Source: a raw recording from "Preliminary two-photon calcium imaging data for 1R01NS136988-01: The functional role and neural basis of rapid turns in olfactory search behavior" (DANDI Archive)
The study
In the fruit fly's central complex, GLNO neurons relay self-motion information through the paired noduli to the EPG compass neurons, which track heading. The authors ask how mechanosensation contributes to estimating self-rotation during rapid flight turns (saccades). They image left and right GLNO neurons in tethered flying flies during mechanical or visual stimuli simulating rotation at different speeds.

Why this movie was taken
It is one of many such recordings, not chosen for what it shows. It films a 3-day-old female Drosophila (sub-03) with R76E11-Gal4 driving GCaMP7f and tdTomato, probably during mechanosensory stimulation (it is also filed under visual motion). The two noduli lie one above the other; which is the fly's left is not stated. Left panel: GCaMP7f, brighter with calcium. Right panel: tdTomato, an activity-independent reference, same field. The channels were assigned from their dynamics because the file's labels appear swapped. The clip covers 59.67 s in 157 frames, about 0.38 s apart, each averaging 6 raw frames (15.7 per s), so faster changes are blurred. Contrast is fixed but differs between panels. Background was subtracted and the image smoothed; motion and bleaching were not corrected. Stimulus times, wing movements and scale are not given.

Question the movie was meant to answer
Does GLNO calcium in each nodulus change during the flight session, when, and how do the two sides compare?

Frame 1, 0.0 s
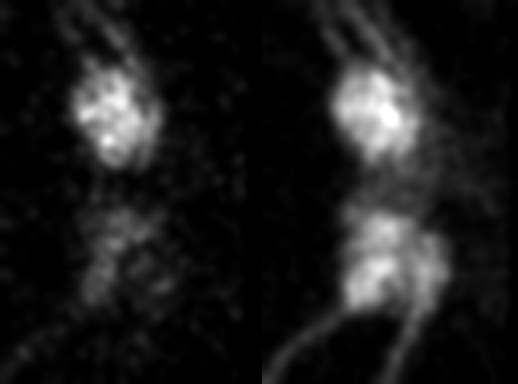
GLNO neurons run from the gall and lateral accessory lobe, where they collect input, to the same-side nodulus, where their boutons end in its dorsal subunit, NO1 (PMC6283239). Here those arbors fill an NO1 on each side, and the tdTomato reference shows a few thin neurites: two joining the lower arbor and three near the upper, one of which seems to run past it. That fits the four GLNO cells, two per hemisphere, in the fly connectome, although the third upper process may belong to another labelled cell. In the connectome GLNO neurons provide input to PEN neurons, which connect back to them (PMC9477501), and a left-right imbalance among PEN neurons shifts the heading bump held by EPG cells (PMC5440168). The difference between the noduli is therefore a plausible signal for turn direction and speed. The experiment asks whether mechanosensory feedback that simulates rotation changes this balance during flight.

At the start the two sides are already unequal. GCaMP7f is bright and patchy throughout the upper nodulus, probably from clusters of axonal boutons, but weak in the lower one, where tdTomato is still strong. Because tdTomato differs much less between the sides, uneven labelling or focus alone is unlikely to explain the gap, so calcium is probably higher in the upper GLNO terminals. A side difference in the amount of GCaMP7f could contribute, and a single frame cannot tell a standing asymmetry from a response already under way. Whether the balance shifts or reverses will be the test.

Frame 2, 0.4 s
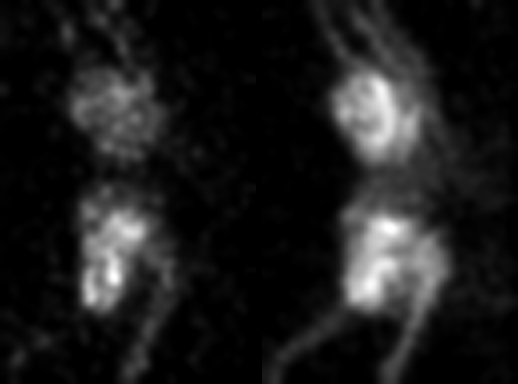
The GLNO balance has reversed in under half a second: calcium has fallen in the upper nodulus and risen in the lower one. GCaMP7f dims across the whole upper arbor while the lower one brightens, most strongly in its main lobe, and one of its incoming neurites becomes visible. tdTomato stays strong on both sides; its texture shifts slightly, suggesting small movement or focus change, but not enough to explain opposite changes. This argues against a fixed difference in GCaMP7f amount as the main cause of the initial asymmetry, which now looks like activity.

The two sides changing in opposition is what a signed rotation signal would look like, perhaps following a change in stimulus or intended turn direction. The upper side's fall is close to the indicator's own decay speed, so drive probably stopped abruptly there. Crossed inhibition upstream, or opposite inputs to the two sides, could produce this; without stimulus times, the trigger is unknown.

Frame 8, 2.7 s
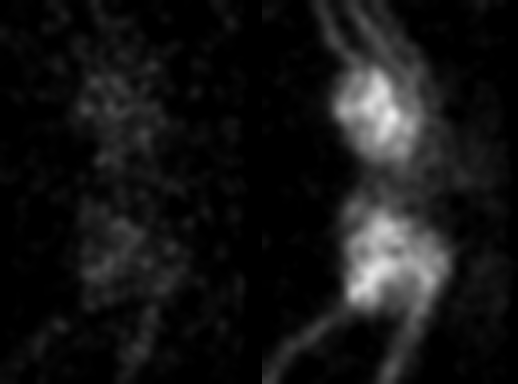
Both sets of GLNO terminals have now gone quiet: the lower nodulus's response was a transient, and its end brought back only a brief, weak response on the upper side. GCaMP7f in the lower arbor stays high until about 0.8 s, then fades across the whole arbor and nears its low level by 1.9 s, while the incoming neurite is still bright at 1.9 s and fades only at 2.3 s. The upper arbor is already dim by 0.8 s, rises slightly at 1.9 to 2.3 s, and is back at its low level at 2.7 s. tdTomato stays strong on both sides, making loss of focus or bleaching an unlikely cause.

The lower side's fall, spread over about a second, probably combines falling drive with the indicator's slow calcium release, so spiking may have ended sooner than the fluorescence suggests; calcium seems slower still to clear from the neurite. The small upper rise leaves room for weak release from suppression, but with both sides low together afterwards, a strict seesaw, in which one side's silence strongly drives the other, looks unlikely. Separate excitatory inputs arriving in turn fit better, perhaps from opposite rotations followed by a pause. If so, PEN neurons would now receive little left-right difference from these cells.

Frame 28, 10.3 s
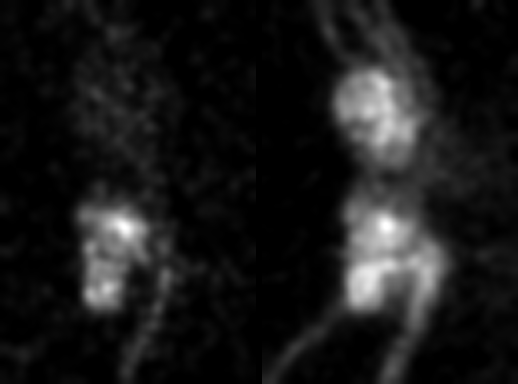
The GLNO drive has returned to the upper side and then passed back to the lower, so the opening sequence was not a one-off. The upper side responds in two steps with the lower side silent throughout: GCaMP7f rises to a moderate level at 3.4 to 3.8 s, sags by 5.0 s, then climbs to a stronger plateau at 5.7 to 6.5 s with its neurites visible. By 6.9 s, within one sample, the upper has halved and the lower arbor is bright. The lower side weakens from 8.0 s, when the upper shows a brief weak response, is lowest at 9.2 s with the upper faint again, and is bright once more by 9.6 to 10.3 s.

The two-step upper bout without any lower response fits direction-selective inputs of varying strength better than a fixed alternation. The one-sample swap after 6.5 s, and the weak upper flicker as the lower side faded, still allow some mutual suppression upstream, though the flicker died while the lower side was still weak.

Within the lower nodulus, calcium is concentrated in the main lobe, with only one of the two tdTomato-labelled neurites clearly visible. The active input may therefore come through a subset of the labelled cells, although thin neurites give weak signals. tdTomato's texture shifts slightly, suggesting small movement, so fine patterns are less reliable than the side difference.

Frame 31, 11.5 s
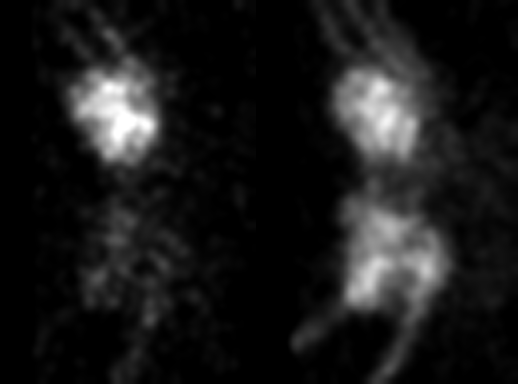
The GLNO drive has passed back to the upper side. The lower arbor is already easing at 10.7 s, while the upper is still near its low level; by 11.1 s the lower has dropped to near-quiet and the upper is already ahead at a moderate level, and by 11.5 s the upper arbor is bright throughout while the lower is almost silent. The fall therefore visibly starts before the rise, so inhibition triggered by the upper cells' activity is unlikely to have started it. Loss of the lower side's own input, then a separate input to the upper side, fits better, perhaps a reversal of simulated rotation.

GCaMP7f rises faster than this two-frame climb, with a half-rise near 0.13 s in fly visual neurons (PMC10060165), so upper drive probably kept building or continued. Calcium is visible in two upper neurites, suggesting that more than one GLNO cell is recruited. tdTomato stays strong in both arbors, although its shifting texture and neurites show some movement.

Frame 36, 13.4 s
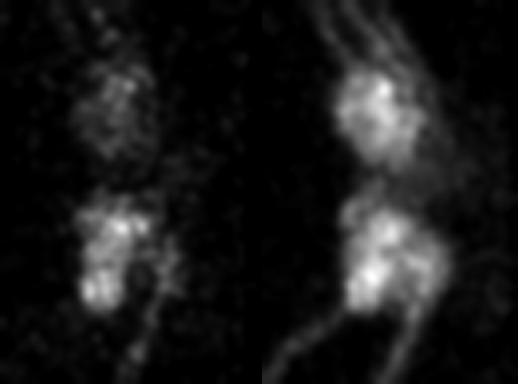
The GLNO drive passes back to the lower side, and again the active side starts to fall before the other visibly rises. The upper terminals hold high calcium until about 11.9 s, then GCaMP7f declines across the whole arbor, clearly by 12.6 s, while the lower arbor is still near its low level. The lower main lobe brightens at 13.0 s and more strongly by 13.4 s, when the upper is dim. Seeing this order in both directions strengthens the case for loss of input ending each bout, as when simulated rotation slows before reversing, although the averaging could hide weak early lower activity.

By 13.4 s, calcium also appears in the lower side lobe and the neurite joining it. The other tdTomato-labelled neurite meets the brightest lobe yet stays dark, although its label is more than half as strong. It could belong to a silent cell, in keeping with my subset idea, unless calcium simply fails to build up in that thin process. tdTomato remains strong in both noduli, so movement cannot explain the swap.

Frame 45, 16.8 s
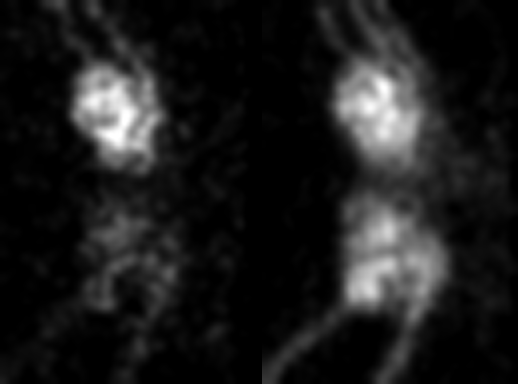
The lower GLNO terminals hold a bout of roughly three seconds, then the drive passes abruptly to the upper side. GCaMP7f in the lower nodulus stays high with modest fading until 15.3 s, dips across the arbor at 15.7 s, and recovers at 16.1 s. tdTomato hardly changes at the dip, so the lower cells' input probably faltered briefly, as around 9.2 s. The upper arbor, whose residual calcium has drained away by 15.3 s, does not rise at all during the dip, so a weakening lower side does not by itself reliably release the upper.

By 16.8 s the whole upper arbor and two of its neurites are bright, while the lower keeps only a faint residue. Because the lower side was brightening shortly before this swap, my earlier idea that each bout ends with a gradual slowing does not hold here; an abrupt reversal of input, or fast cross-inhibition, fits as well.

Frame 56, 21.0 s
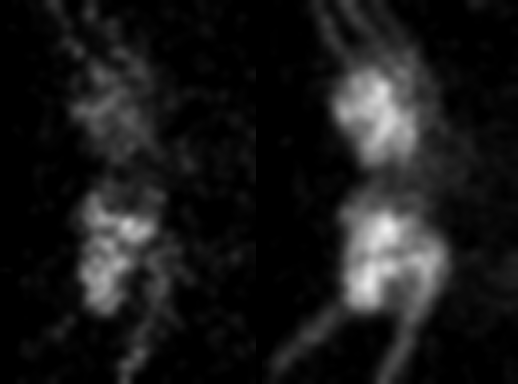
The upper GLNO terminals hold a bout of about three seconds, then drive shifts gradually to the lower side, this time with the lower side rising first. GCaMP7f stays high across the upper arbor through 19.5 s, while residual calcium in the lower arbor drains away by about 18.4 to 19.1 s. The lower main lobe is already brightening at 19.5 s. Both sides are at similar, modest levels at 20.3 s, and by 21.0 s the lower is clearly ahead, with calcium also in the neurite joining its side lobe. tdTomato remains strong on both sides.

The fall-before-rise order I noted at 11.5 and 13.4 s is therefore not a general rule, and suppression of the upper side by whatever drives the lower becomes possible again. Slow calcium release from the indicator could still hide an earlier drop in upper drive. The slower crossover, compared with the abrupt swap before 16.8 s, probably reflects graded opposing inputs, perhaps a gentler reversal of rotation.

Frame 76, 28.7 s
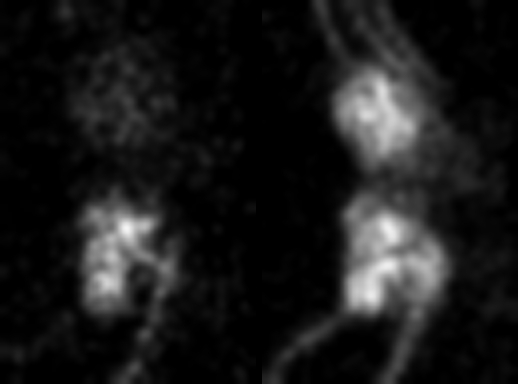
The GLNO drive stays with the lower side, interrupted by a two-step pause, with no upper bout during it. GCaMP7f in the lower arbor remains high through 24.5 s, falls to about half at 24.9 to 25.2 s, recovers for a single sample at 25.6 s, then sinks to near its low level at 26.4 to 26.8 s. It is strong again by 27.5 s and holds at 28.7 s. tdTomato stays strong, so neither bleaching nor focus loss explains these dips.

The upper terminals drain to a faint residue and stay there, apart from a slight flicker at 27.2 s when the lower side was already recovering. This longer, deeper lower pause therefore strengthens the case that the upper cells need their own excitatory input and are not simply released when the lower side weakens. Repeated rotation in one direction, or input that falters and stops, could produce this pattern.

At 28.7 s, calcium outlines a thin process that seems to run from the active neurite past the side lobe into the main lobe. This supports the subset idea: cells entering by this neurite could supply the main lobe, while the other labelled neurite stays dark.

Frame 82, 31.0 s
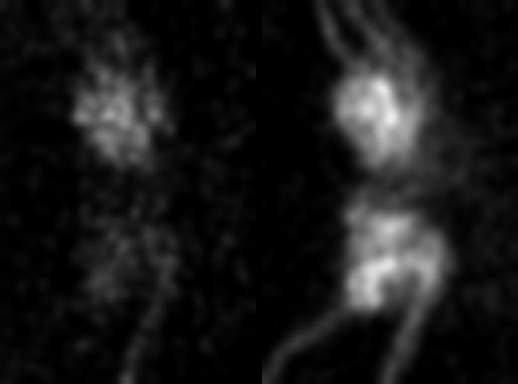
The lower GLNO terminals end their second bout, and the drive then passes gradually to the upper side, with the fall coming first. GCaMP7f in the lower main lobe stays high through 29.5 s, drops across the arbor at 29.8 s and is already weak by 30.2 s, while the upper arbor is still near its faint residue. The upper terminals rise clearly only at 30.6 s and are moderately bright throughout at 31.0 s. tdTomato stays strong on both sides, with only small texture shifts.

This resembles the handover before 11.5 s: upper activity strong enough to see cannot have started the lower side's decline. Loss of the lower input followed by a growing upper input, as in a slowing and reversal of rotation, would fit, although an upstream signal could suppress the lower cells first.

The lower neurite remains faintly visible as its arbor quiets, probably from slower calcium clearance or weak continuing activity.

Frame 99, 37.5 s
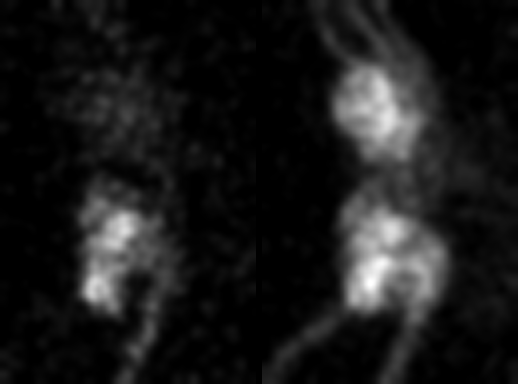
The GLNO drive reverses several times here, and the upper rise at 31.0 s proves to be a brief partial response rather than the start of a sustained bout, as my last note implied. By 32.1 s the upper arbor has faded and the lower main lobe is moderately bright. By 33.3 s the upper terminals are strongly active, with two neurites visible, and they stay so at 34.4 s.

That bout then ends in a pause: upper GCaMP7f falls by 35.2 s without a lower rise, and both sides are weak at 36.3 s, with only a hint of calcium in the lower main lobe. The lower arbor and its neurite are bright by 37.5 s. tdTomato stays strong throughout.

Short and long bouts now occur on both sides, which fits rotation commands of varying duration, or the fly's own turns, better than one fixed-period oscillation. The shared low again suggests separate excitatory inputs rather than release from inhibition.

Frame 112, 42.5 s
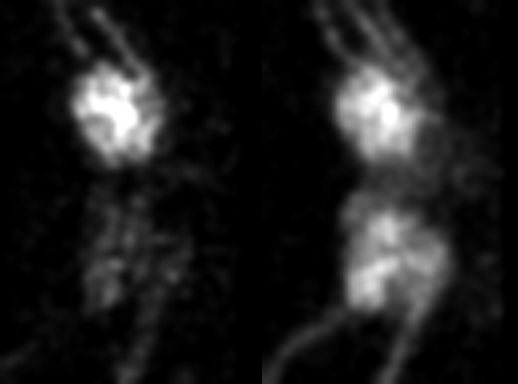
The GLNO drive drains from the lower side, flickers weakly on the upper, returns to the lower, then swings hard to the upper. GCaMP7f in the lower arbor fades through 39.0 s and is weak by 39.8 s, while the upper terminals rise only slightly, staying modest at 40.9 s. The lower arbor and its neurite are bright again at 41.7 s, yet by 42.5 s only a residue remains and the whole upper arbor, with two neurites, is strongly active. tdTomato brightens slightly in the upper nodulus, far too little to explain this.

The small upper rise as the lower side fell quiet, and its slight drop when the lower side returned, would fit weak mutual suppression. It is too small to account for the later surge, which probably needs strong excitatory input, perhaps from a fast reversal of rotation. Bouts thus differ in strength as well as duration, as a graded turn-speed signal might, though stimulus timing is needed to test that.

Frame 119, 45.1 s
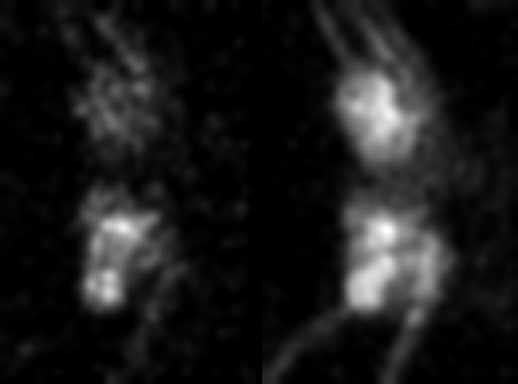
The GLNO drive ends its strong upper bout and passes to the lower side, with the upper fall clearly first. GCaMP7f in the upper arbor stays high through 43.6 s, eases at 44.0 s and has lost about two fifths of its response by 44.4 s, while the lower terminals, drained of residual calcium, are still at their low level. The lower arbor shows only a hint of a rise at 44.8 s, then its main lobe brightens sharply by 45.1 s as the upper fades to a residue. The tdTomato signal in the lower main lobe brightens a little too, which probably reflects GCaMP7f light leaking into that channel and is far less than the GCaMP7f change.

So even a strong upper bout can wane before lower activity is visible, which fits fading upper input followed by a separate, abrupt lower drive, perhaps slowing before a reversal of rotation. Within the lower nodulus, the main lobe leads while the side lobe and neurite remain weak, as at 13.0 s. This could reflect faster calcium entry at dense terminals or cells recruited in turn.

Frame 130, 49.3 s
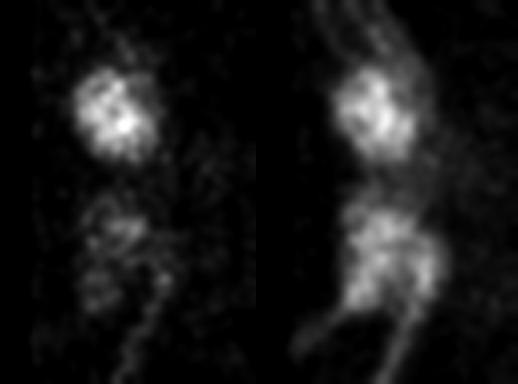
The GLNO drive peaks on the lower side, moves weakly to the upper, returns briefly to the lower, then swings hard to the upper. GCaMP7f in the lower main lobe is strongest at 45.9 s, is fading by 46.7 s while the upper is still low, and is weak at 47.4 to 47.8 s, when the upper terminals reach only a modest level. The lower arbor is bright again at 48.6 s, but by 49.3 s the whole upper arbor is strongly active.

This closely resembles the sequence leading to 42.5 s, where a weak upper response and a lower bout also preceded a strong upper one. Two repeats could reflect a recurring stimulus pattern, or chance. A weak then a strong response in the same terminals again fits graded input.

The lower neurite lights up after its main lobe and stays visible as the arbor fades, which favours slower calcium kinetics there over cells recruited in turn. tdTomato in the lower nodulus softens at 49.3 s, so movement may slightly exaggerate that side's fall, but not the upper rise.

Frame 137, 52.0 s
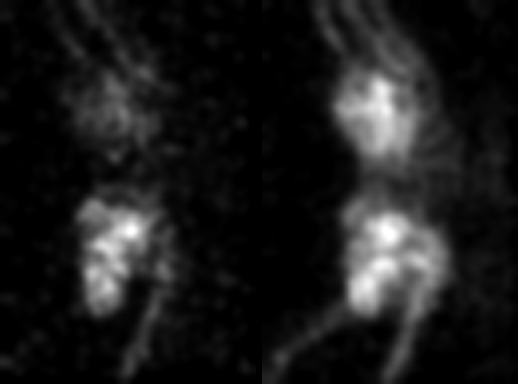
The upper GLNO terminals hold a strong bout of about two seconds, then drive passes quickly to the lower side. GCaMP7f stays high across the upper arbor through 50.9 s while the lower residue drains. The upper falls by about a quarter of its response at 51.3 s with the lower still quiet, then both are modest at 51.6 s, and by 52.0 s the lower main lobe is bright while the upper is faint. The first decline again precedes any visible lower activity, but most of the exchange overlaps, so either an opposite input or cross-inhibition could drive it.

The weak-upper, lower, strong-upper, lower sequence ending at 45.1 s has now recurred with each step about 6.8 s later. That could reflect a repeating stimulus or flight pattern, but two repeats are weak evidence, and the responses before this sequence showed no such spacing.

Calcium in two upper neurites becomes clear as the bout continues and outlasts the arbor's fall, matching the slower kinetics suggested on the lower side. tdTomato in these neurites also sharpens, so movement or a focus change may contribute.

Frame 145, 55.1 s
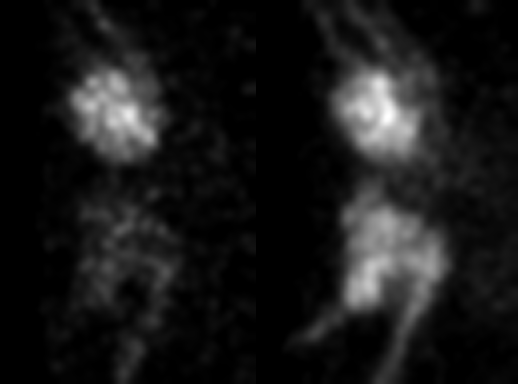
The lower GLNO terminals hold their drive for about two seconds, then it passes to the upper side, this time with the two responses overlapping. GCaMP7f in the lower main lobe stays high through 53.2 s and eases at 53.6 to 53.9 s, while the upper is still faint. At 54.3 s the upper arbor is already moderately active although the lower still holds about three quarters of its response. The lower falls clearly only at 54.7 s as the upper passes half strength, and by 55.1 s the upper is strong throughout while the lower keeps a residue. Partial loss of lower input may have come first, but most of its fall accompanies the upper rise, so suppression by whatever drives the upper cells, or directly opposed inputs, fits as well. The brain moves from 54.3 s and tdTomato in both noduli dims, so movement may exaggerate the lower fall, but not the upper rise.

The 6.8 s repeat in my last note predicts only a weak upper response here, soon replaced by lower activity. This stronger upper response weakens the case for a fixed repeat; variable commands or the fly's own turns become more plausible.

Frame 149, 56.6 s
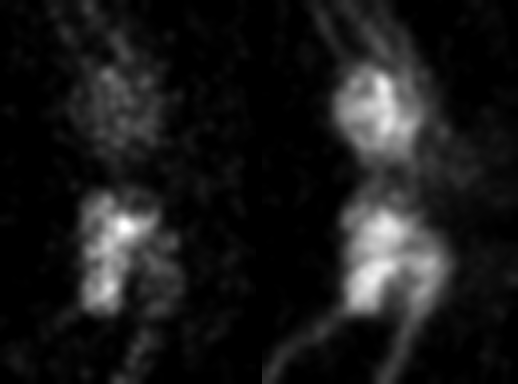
The upper GLNO terminals hold a strong bout for only about a second more, then the drive passes quickly to the lower side. GCaMP7f peaks across the upper arbor at 55.5 s and stays high at 55.8 s, while the lower residue drains. At 56.2 s the upper is already falling as the lower begins a modest rise, and by 56.6 s the lower main lobe is bright and the upper faint. With fall and rise in the same sample, their order is unresolved: a rapid reversal of opposing inputs or cross-inhibition would fit. tdTomato stays strong on both sides.

The 6.8 s repeat I proposed at 52.0 s now fails: it predicted lower activity near 55.4 s and strong upper activity near 56.1 s, roughly the opposite of what occurred. Irregular commands or self-generated turns remain likelier.

The lower neurite stayed visible at 55.5 s as its arbor emptied, and is weak now while the main lobe is bright, again favouring slower calcium kinetics there.

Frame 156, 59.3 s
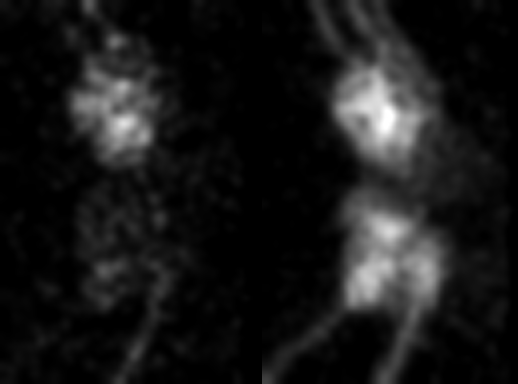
The lower GLNO terminals hold their drive for about a second and a half, then lose it before the upper side takes over. GCaMP7f in the lower main lobe stays high through 57.4 s, eases by 58.1 s and has fallen to about a third of its response by 58.5 s, while the upper arbor is still at its faint residue. Both sides are dim at 58.9 s, and the whole upper arbor is moderately bright by 59.3 s, about half of its strongest responses. This again fits fading lower input followed by a separate upper drive, though upstream suppression could come first. tdTomato's texture shifts in both noduli, but far too little to explain the swap.

The lower neurite gains calcium during the bout and remains visible after its arbor empties, supporting slower kinetics there.

Strong responses have alternated irregularly so far, with shared lows, and overlap between the sides has been brief and partial, as during swaps such as 54.7 s. PEN neurons could thus receive a signed left-right difference; whether mechanosensation or the fly's own turning drives it needs stimulus and wing records.

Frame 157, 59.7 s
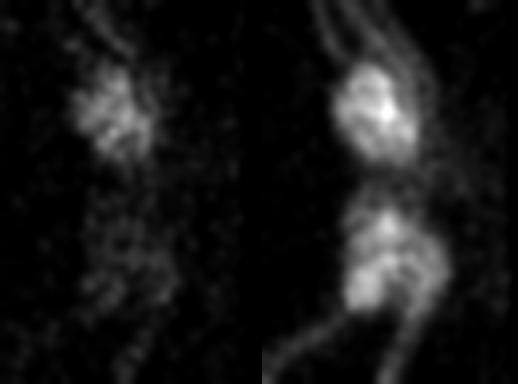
The upper GLNO terminals keep their drive as the clip ends, but calcium there is no longer climbing. GCaMP7f remains raised across the whole upper arbor at 59.7 s, about a tenth dimmer than at 59.3 s and without its brightest patches. tdTomato changes texture in both noduli, but its overall level in the upper one is unchanged, so loss of focus is unlikely to account for the dip, which is small enough to be ordinary fluctuation. A brief, partial response like the one at 31.0 s is possible, but one sample cannot show whether the bout is ending.

The lower arbor stays at a faint residue, with no sign of a new response. Its neurite, still visible at 59.3 s, has now faded too, as expected if calcium clears more slowly there than in the terminals. The left-right difference available to PEN neurons therefore still favours the upper side, by a slightly smaller margin.

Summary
GLNO neurons carry self-motion signals to the noduli, where, in the connectome, they provide input to PEN neurons (PMC9477501), which shift the EPG heading bump (PMC5440168). A left-right difference in GLNO output could therefore signal turn direction and speed. Over the minute, strong calcium alternated between the noduli; both exceeded half of their range together in only one sample, mid-swap at 42.1 s. The upper terminals began active, and the balance reversed by 0.4 s. Both sides were quiet at 2.7 s, 26.4 to 26.8 s and 36.3 s. Bouts lasted from under a second to several seconds: lower about 13 to 16 s, upper about 16.8 to 19.9 s, lower about 21 to 29.5 s with a deep pause at 26.4 to 26.8 s. Later bouts were mostly shorter, with strong upper responses around 33, 43, 50 and 55.5 s, and weaker ones near 31.0, 40.5 and 47 s. The clip ended with the upper side moderately active. tdTomato stayed strong in both noduli and changed far less than GCaMP7f, so movement or bleaching cannot explain these swings; its small changes followed the same side's GCaMP7f, probably through light leaking between channels.

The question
The movie answers this partly. GLNO calcium changes repeatedly in both noduli and the sides mostly act in opposition (correlation about -0.7): upper dominant at 0.0, 31.0 and 59.7 s, lower dominant at 13.4 and 52.0 s. The relation is not a strict seesaw, because both sides were low together several times, and the lower pauses at 15.7 and 26.4 to 26.8 s released no real upper response. Weak upper rises as the lower side faded (1.9, 8.0, 40.5 and 47 s) leave room for mild mutual suppression. Peak sizes cannot be compared fairly without normalisation. What drives the changes and which nodulus is left cannot be told without stimulus and wing records. Similar alternation appears in one other fly filed under mechanosensory stimulation and in two under visual motion, and only weakly in a further mechanosensory fly, so it is not specific to mechanosensation and could include the fly's own turning.

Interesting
1. The active side often fell before the other visibly rose (10.7, 29.8, 44.4, 58.5 s). In other swaps both changed together (6.9, 16.4, 42.1 s), and at 19.5 and 54.3 s the newly active side rose while the old one was still high. Separate excitatory inputs explain the clear gaps better than release from inhibition, but direct opposition remains possible in the fast swaps, and PEN neurons, which connect back to GLNO cells, could contribute. Moderately sure; indicator decay and averaging blur the order. Test: analyse the raw 15.7 Hz frames, then silence GLNO cells on one side.

2. Neurites on both sides followed their arbors by a fraction of a second and outlasted them (lower at 49.3 and 59.3 s, upper at 51.3 to 51.6 s), probably from slower calcium kinetics. On each side, one tdTomato-labelled process showed almost no calcium response: the other lower neurite, and a third upper process that seems to run past the arbor. These may be silent or differently tuned cells, or another labelled type. Fairly sure of both observations, unsure of cell identity. Test: label and image single cells.

3. Bouts varied in strength and duration, and an apparent 6.8 s repeat failed by 56.6 s. This could reflect graded commands or spontaneous turns. Unsure. Test: align calcium with stimulus velocity and wingbeat asymmetry, including periods without stimuli.

